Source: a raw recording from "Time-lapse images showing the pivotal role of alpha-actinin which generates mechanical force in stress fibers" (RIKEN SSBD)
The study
The authors express in mouse C2C12 myoblasts either an shRNA against all four isoforms of the actin crosslinker alpha-actinin or a non-targeting shRNA, and compare stress fibers and cell behaviour. The collection holds two-colour confocal time-lapses, FRAP of GFP-actin on a stress fiber, and 4-hour phase-contrast migration movies.

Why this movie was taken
It is one of several knockdown recordings, with non-targeting controls filmed for comparison, made to follow myosin and actin in stress fibers. "actKO" in the file name means knockdown, not knockout. It shows one live knockdown cell on a fibronectin-coated dish, 3-8 h after seeding, at 37 C and 5% CO2. Green is myosin IIA-GFP; magenta is LifeAct-mCherry (filamentous actin, including stress fibers); overlap looks white. A single confocal plane, 21 frames 30 s apart, 0 to 10 min; 0.108 µm per pixel, field 104 µm wide. No stimulus or drug is recorded. Contrast is fixed separately per channel, so colour balance does not give relative protein amounts. There is no drift or bleaching correction; gradual dimming or colour shift is probably photobleaching.

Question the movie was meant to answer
How are myosin IIA and filamentous actin arranged in an alpha-actinin-knockdown cell, and does either arrangement, or the cell's outline, change over 10 min?

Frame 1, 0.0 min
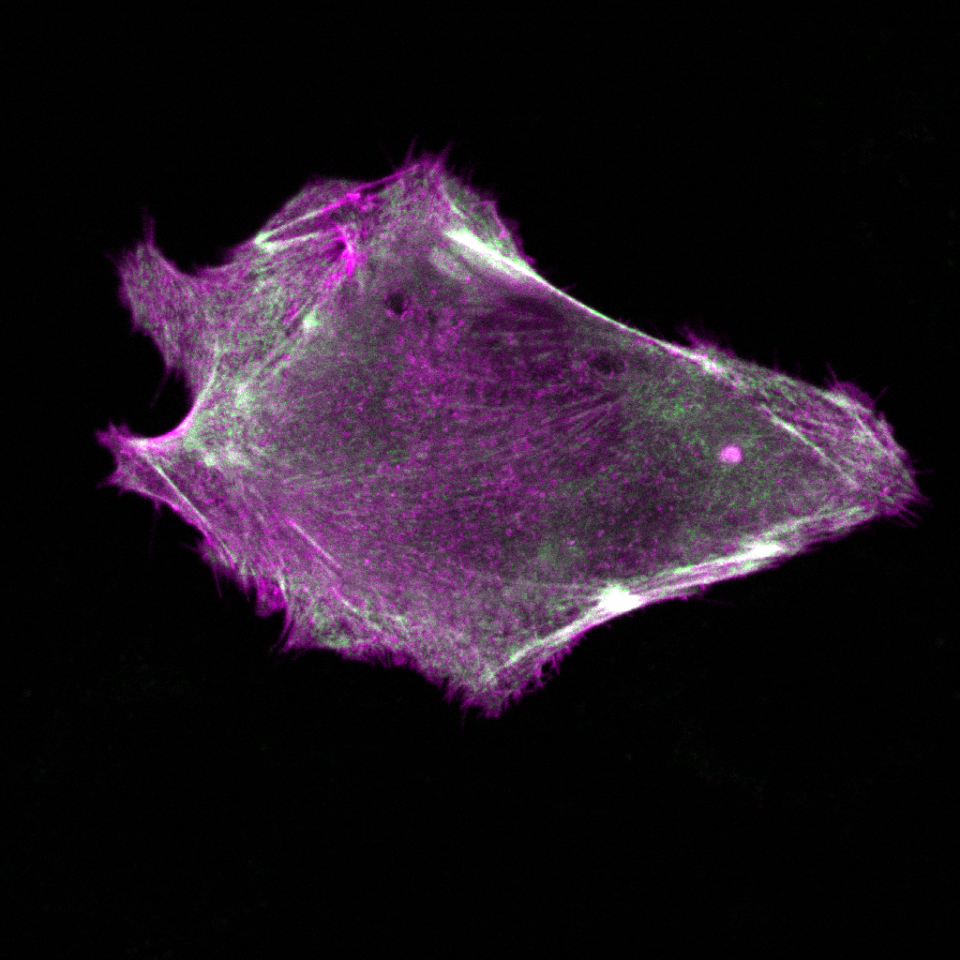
This C2C12 myoblast is spread on fibronectin and pulls on it through actomyosin. Myosin IIA filaments slide actin filaments, integrin adhesions anchor the bundles, and crosslinkers hold the filaments together. In ordinary stress fibers, alpha-actinin alternates with myosin along the bundle, giving a sarcomere-like repeat. The knockdown asks what organization, and how much stability, remains when that crosslinker is depleted.

Here the cell still builds contractile bundles, but the thick ones lie at its margins. Cables carrying both LifeAct and myosin IIA run along its two long sides, and an actomyosin line follows the concave edge between two protrusions. In U2OS cells such arcs are explained by line tension in the edge bundle balancing surface tension in the cortex (PMC8391736). The interior has only sparse, thin fibers, but they are contractile too: fine myosin IIA streaks run along them, often clearer than their actin. I see no clear myosin banding. In the lobes beside the concave arc, myosin IIA lies in a fine mesh with actin, probably cortical network not gathered into bundles. Near one lobe, short bundles converge on a myosin-poor actin focus, whose nature is uncertain. Myosin-poor actin spikes fringe much of the outline; they could be filopodia or retraction fibers, which only motion will separate.

Two control cells filmed the same way have far more aligned interior fibers, but so do three other knockdown cells. The bare interior is therefore partly this cell's own character, and one confocal plane may miss dorsal fibers.

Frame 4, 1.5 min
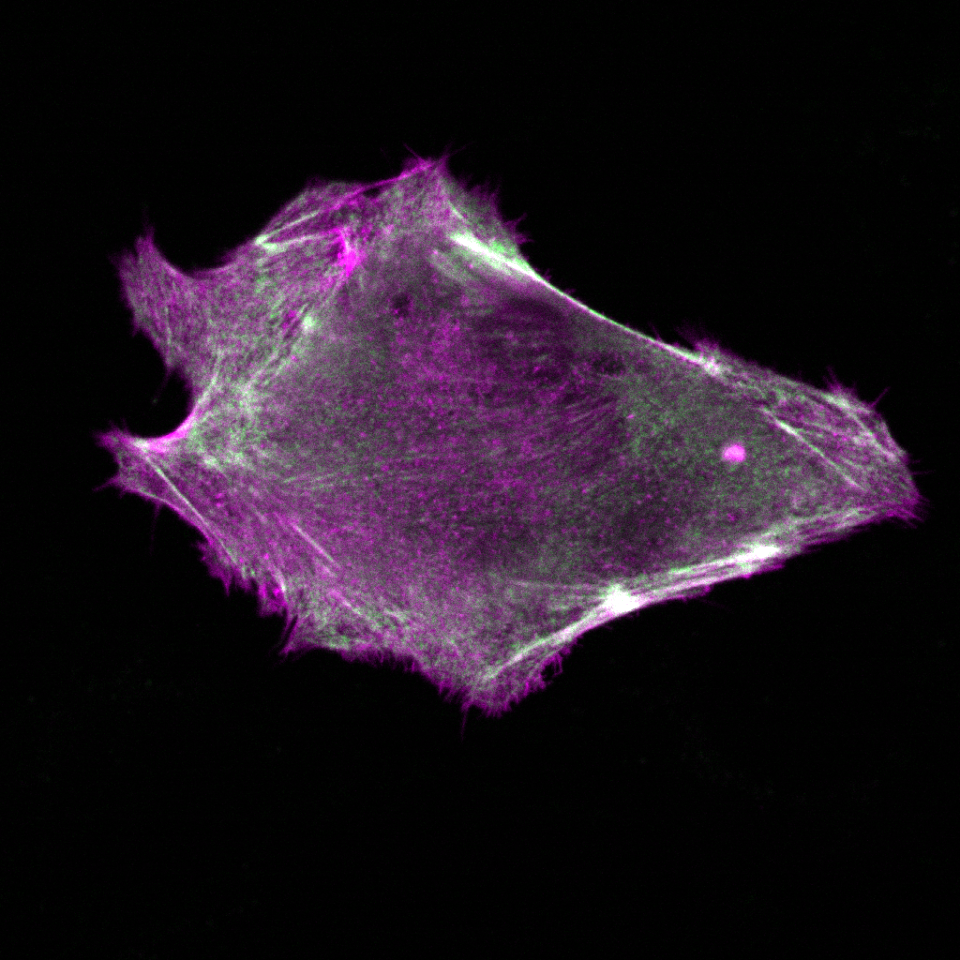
The cell holds its contractile frame nearly still over these 90 s while the finer actomyosin network keeps rearranging. The thick cables along both long sides and the arc between the protrusions keep their myosin IIA and LifeAct, and none visibly snaps, slides or shortens. Their ends also stay put, so pull and anchorage are probably close to balanced. That is short-term stability despite the knockdown; other crosslinkers or residual alpha-actinin could contribute, but this movie cannot tell which.

The mesh in the lobe behaves differently: its fine texture changes from frame to frame, as expected if small filaments turn over and myosin clusters regroup, although noise adds to the flicker. The myosin-poor actin focus persists in place, so it is not a brief burst of assembly. Edge spikes shift slightly without moving the outline, so neither protrusion nor retraction dominates yet. The central fibers look fainter, but a small focus change could explain that.

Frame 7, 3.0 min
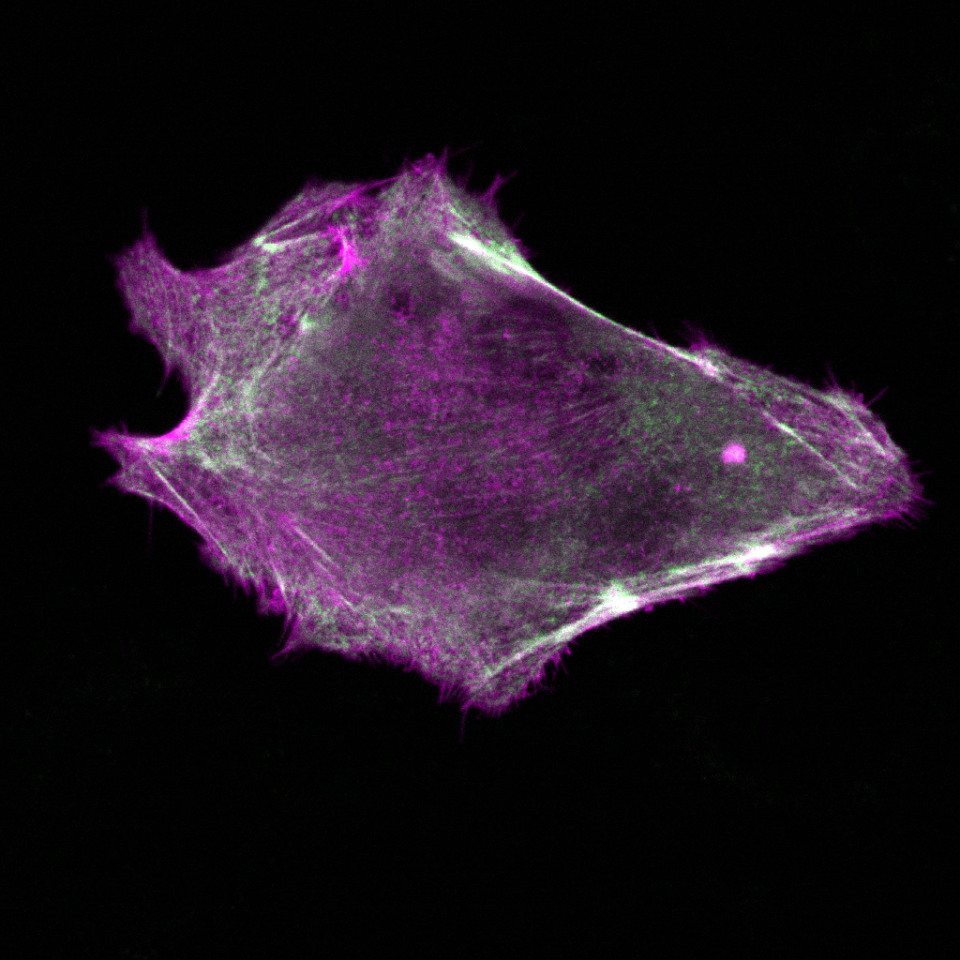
The cell keeps its anchored contractile frame while it takes apart a smaller bundle and remodels actin at its rim, so knockdown has not left its main bundles visibly failing on this timescale. Both side cables and the concave arc hold their course and their myosin IIA, with no break, slide or shortening, which supports the earlier reading of balanced pull and anchorage.

Of the two short bundles that fan from one point on the upper lobe's edge, the outer one loses more than half of its LifeAct line by 3.0 min but only about a third of its myosin IIA line. Its actin is leaving faster than its motors, probably by disassembly, while its neighbour stays intact, so this is not general bleaching.

At the upper margin, beside the end of one long cable, the edge draws back slightly around a myosin-poor actin corner by 2.5 min. A spike then grows from that corner, its tip advancing about 1.7 µm beyond the earlier edge between 2.5 and 3.0 min. Retraction left the corner standing, but the outward growth favours a filopodium driven by actin polymerization at its tip; this applies to that spike, not to the whole fringe.

Between the lobe mesh and the cell body, the straight actin and myosin strands become less distinct by 3.0 min. Thin central fibers are still visible, so their earlier fading was not disassembly.

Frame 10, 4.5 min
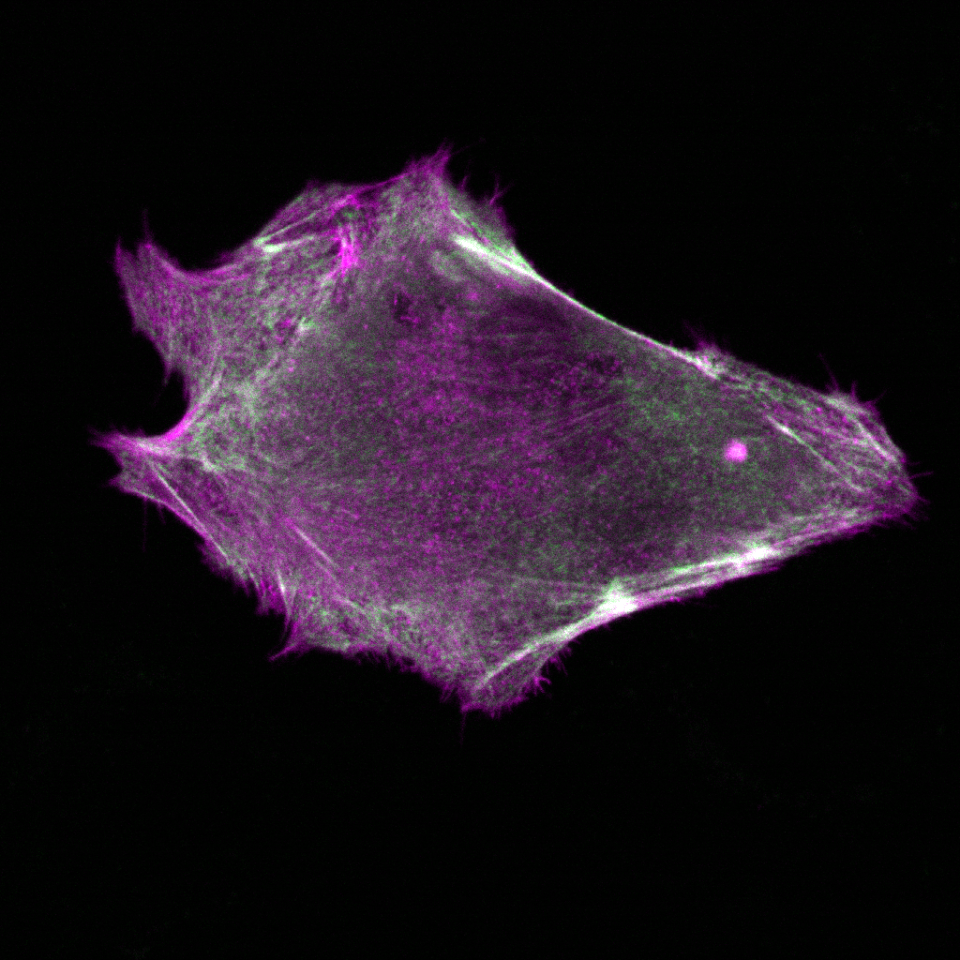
The knockdown cell keeps its side cables while the finer actomyosin at and behind the concave arc loosens and regroups. The arc's line, a single compact bundle at 3.0 min, splays into strands by 4.5 min: its LifeAct line loses over a third of its contrast and its myosin IIA line about a fifth, beyond bleaching, while the margin keeps its curve. At 3.0 and 3.5 min a thin curved streak of actin and myosin IIA still bounds the lobe mesh; by 4.0 min most of it has dispersed into patchy mesh. By 4.5 min a straighter actin strand shows again along the boundary with the cell body. Probably filaments disassemble here while myosin regathers others nearby. Weak crosslinking could favour such turnover, but this cell alone cannot show that.

One of the myosin IIA-rich knots on that boundary is also shrinking. Near the pointed end, the interior end of a long inner bundle begins to draw toward the tip.

The nearby myosin-poor actin focus stays in place but looks more divided into strands. At the tip of the upper lobe, a corner pushes out as an actin-rich, myosin-poor point by 4.0 min and remains, consistent with local polymerization. This is small-scale protrusion; the cell as a whole has not moved.

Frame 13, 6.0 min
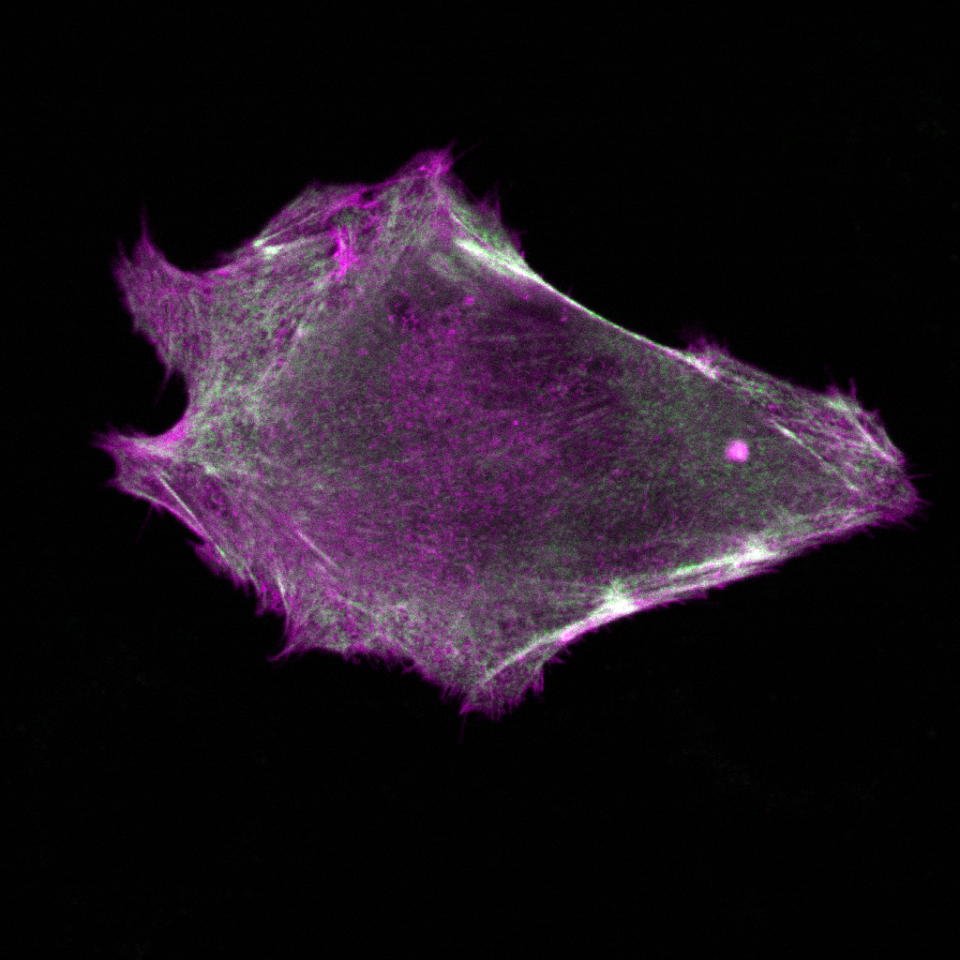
The knockdown cell dismantles some of its actomyosin lines and starts a new one, while its side cables and outline stay put. The line along the concave arc loses its myosin IIA contrast and by 6.0 min is no stronger than the surrounding mesh, with only weak actin strands left. The margin nevertheless keeps its curve, so anchorage and the remaining edge and cortical network probably still hold it. The outer short bundle in the upper lobe has also lost most of its myosin IIA line.

Between the actin focus and the cell's upper corner, the opposite happens: a myosin IIA streak about 3 µm long condenses from the mesh and is clear by 6.0 min, with only weak LifeAct contrast. This is probably myosin filaments clustering and drawing actin into a bundle. Along the boundary between the lobe mesh and the cell body, thin strands form a longer track by 6.0 min, so the loosening there was reversible.

Near the pointed end, the interior end of the long inner bundle continues to recede toward the tip. The myosin-poor actin focus narrows and dims slightly while staying in place.

The corner that protruded from the upper lobe largely withdraws by 6.0 min, leaving a thin spike, while the neighbouring point becomes more prominent: local exploration, without net advance.

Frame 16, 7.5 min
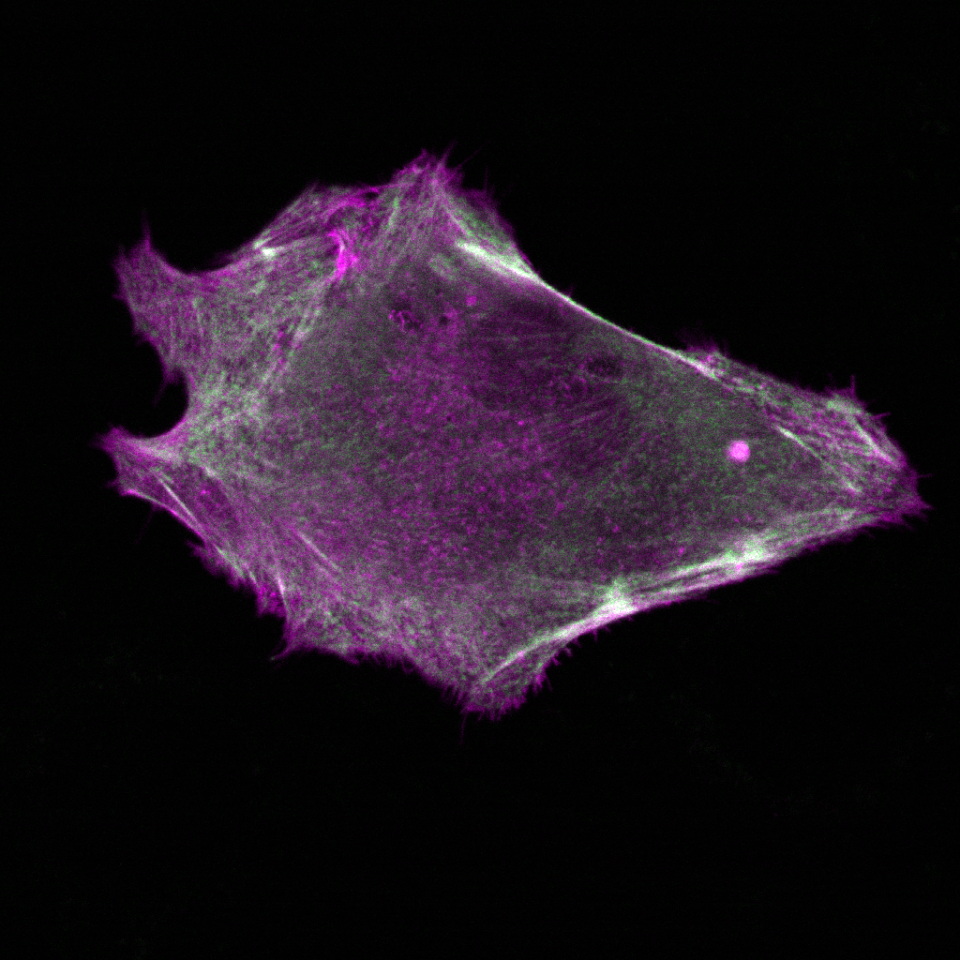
The knockdown cell keeps gathering actomyosin into new lines while its outer frame stays anchored. The myosin IIA streak between the actin focus and the upper corner strengthens through 7.5 min, consistent with more myosin filaments joining a forming bundle. The strands along the border between the lobe mesh and the cell body also persist and now run almost continuously up to the myosin-poor actin focus. The remaining short bundle in the upper lobe begins to lose its line from 6.5 min, so assembly and loss go on side by side. The focus itself only fluctuates in width and brightness.

At the pointed end, actin fills in between spikes and pushes out a small myosin-poor sheet, adding about 3 µm² from 6.0 to 7.5 min. This is probably lamellipodial polymerization, a local advance too small to move the cell.

Deeper in the cell, actin around a dark round gap brightens as dots at 6.5 min, then as curved outlines by 7.0 to 7.5 min. Similar fainter outlines edged this gap earlier, so this is a stronger phase of a recurring pattern, perhaps actin assembling around a vesicle or vacuole.

The long lower cable keeps its path as several strands, which were already present at the start. At the upper corner, the prominent point gives way to several fine spikes without net advance.

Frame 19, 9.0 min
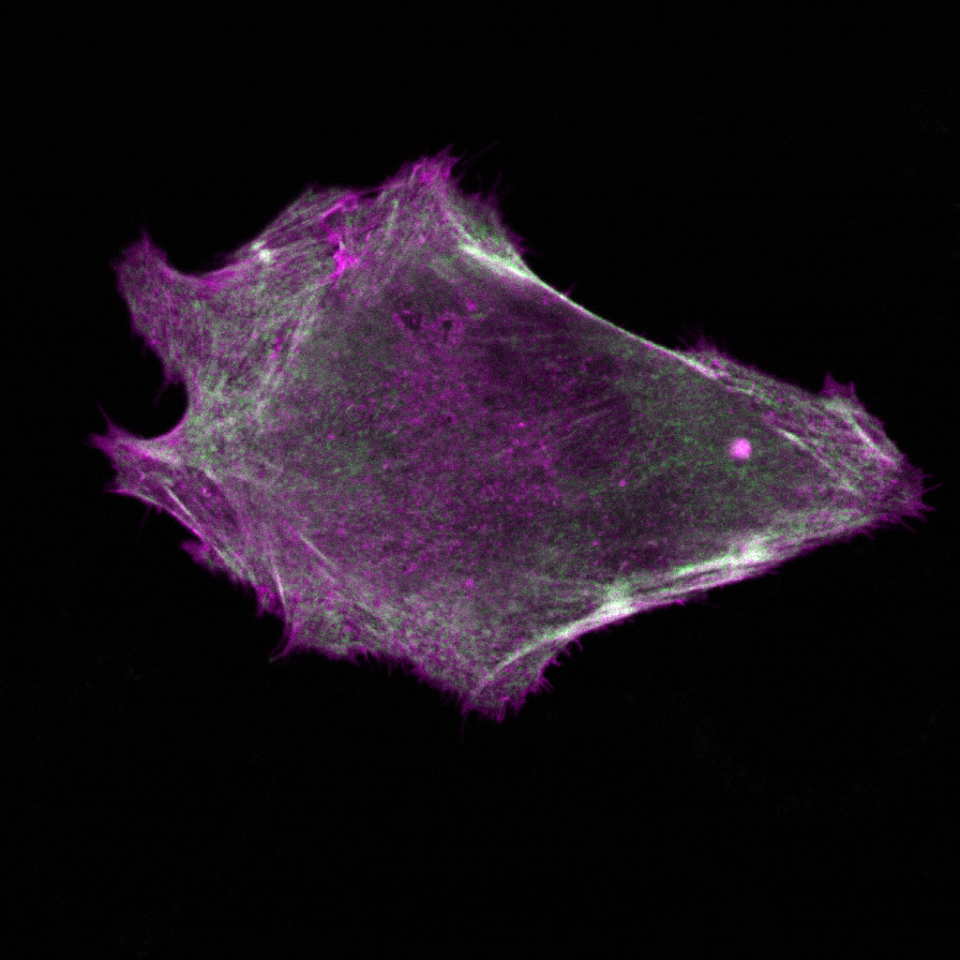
The knockdown cell keeps its gathered actomyosin in place along the border between the lobe mesh and the cell body. The border streaks stay through 9.0 min, now resolved as several roughly parallel strands carrying LifeAct and myosin IIA. They remain a loose band rather than a compact cable; weak crosslinking could explain that, but this cell alone cannot test it. The newer myosin IIA streak near the upper corner grows longer into the cell, while the last short bundle in the upper lobe loses about half of its remaining line. Contractile material is therefore being redistributed among small bundles. The side cables hold their course, and the concave margin keeps its shape although its actomyosin line does not re-form.

At the pointed end, the myosin-poor actin sheet spreads further and is broadest around 8.5 min, with fine spikes extending from it, consistent with branched-network growth plus filopodia.

Around the small dark gaps, the curved actin outlines break into dots by 8.0 min and are mostly gone by 8.5 min, while the gaps remain visible; a partial outline reappears around the smaller gap by 9.0 min. That favours actin turning over around persistent compartments, probably vacuoles or large vesicles, over a simple focus shift.

At the lower protrusion a fine actin spike points outward by 9.0 min, with no net advance of the cell.

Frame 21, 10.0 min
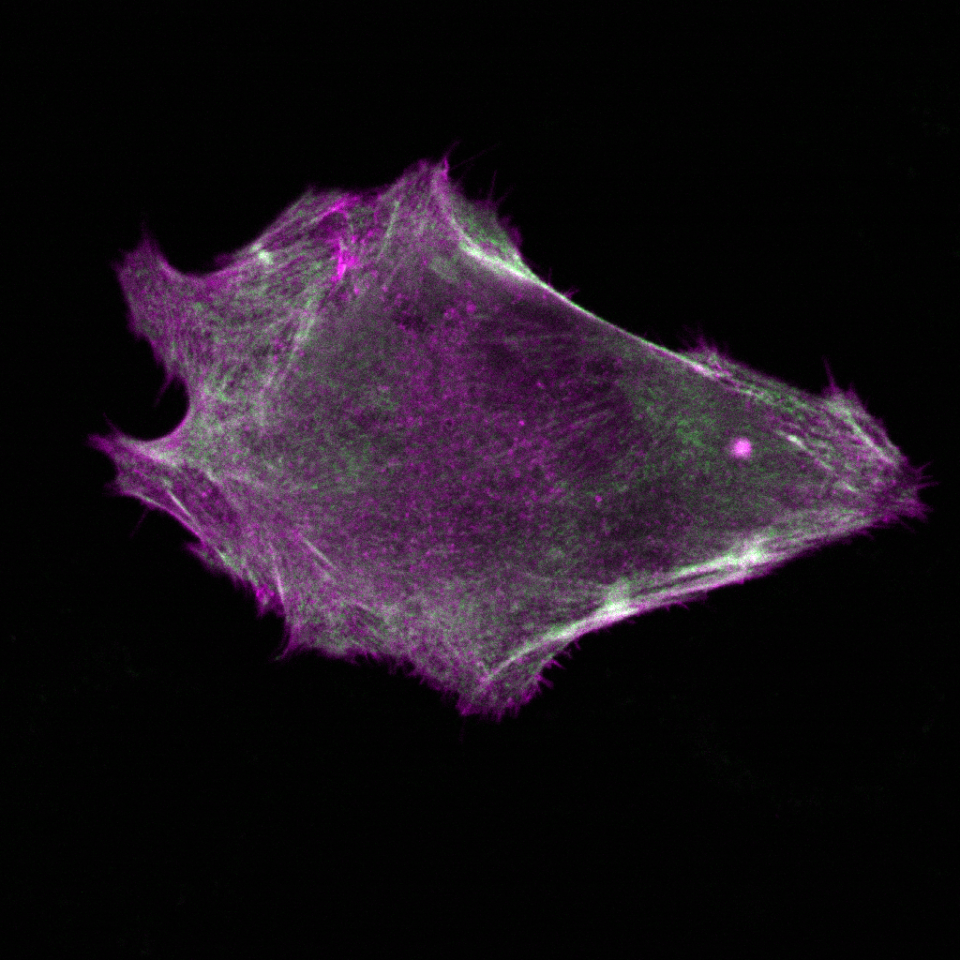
The knockdown cell ends the recording with its side cables and outline intact, while its thinner contractile bundles are still being lost and built. The side cables keep their course and myosin IIA; the concave margin keeps its shape, but its former actomyosin line is not restored. The last short bundle in the upper lobe disperses by 10.0 min, leaving a compact myosin IIA-rich spot where the two bundles met. The newer streak near the upper corner now extends about 5 µm, so the cell can still assemble a bundle with alpha-actinin depleted. Near the pointed end, the inner bundle is about 3 µm shorter than at the start: its interior end has moved tipward, and its brightest myosin-rich segment has moved about 1 µm the same way. Contraction or slippage along the bundle fits that better than disassembly alone.

At the rim, the actin sheet at the pointed end partly withdraws, leaving spikes, and fine spikes extend from the upper corner, probably filopodia.

The smaller dark gap is hard to find by 10.0 min, while the larger remains as a patchy dark area. Sharpness across the cell does not change, so a general focus shift is unlikely, though a vesicle may leave the plane.

Over 10 min, then, this cell's outline shifts at only about 1% of its area in small gains and losses, while its finer bundles turn over. One cell cannot show whether alpha-actinin loss causes that.

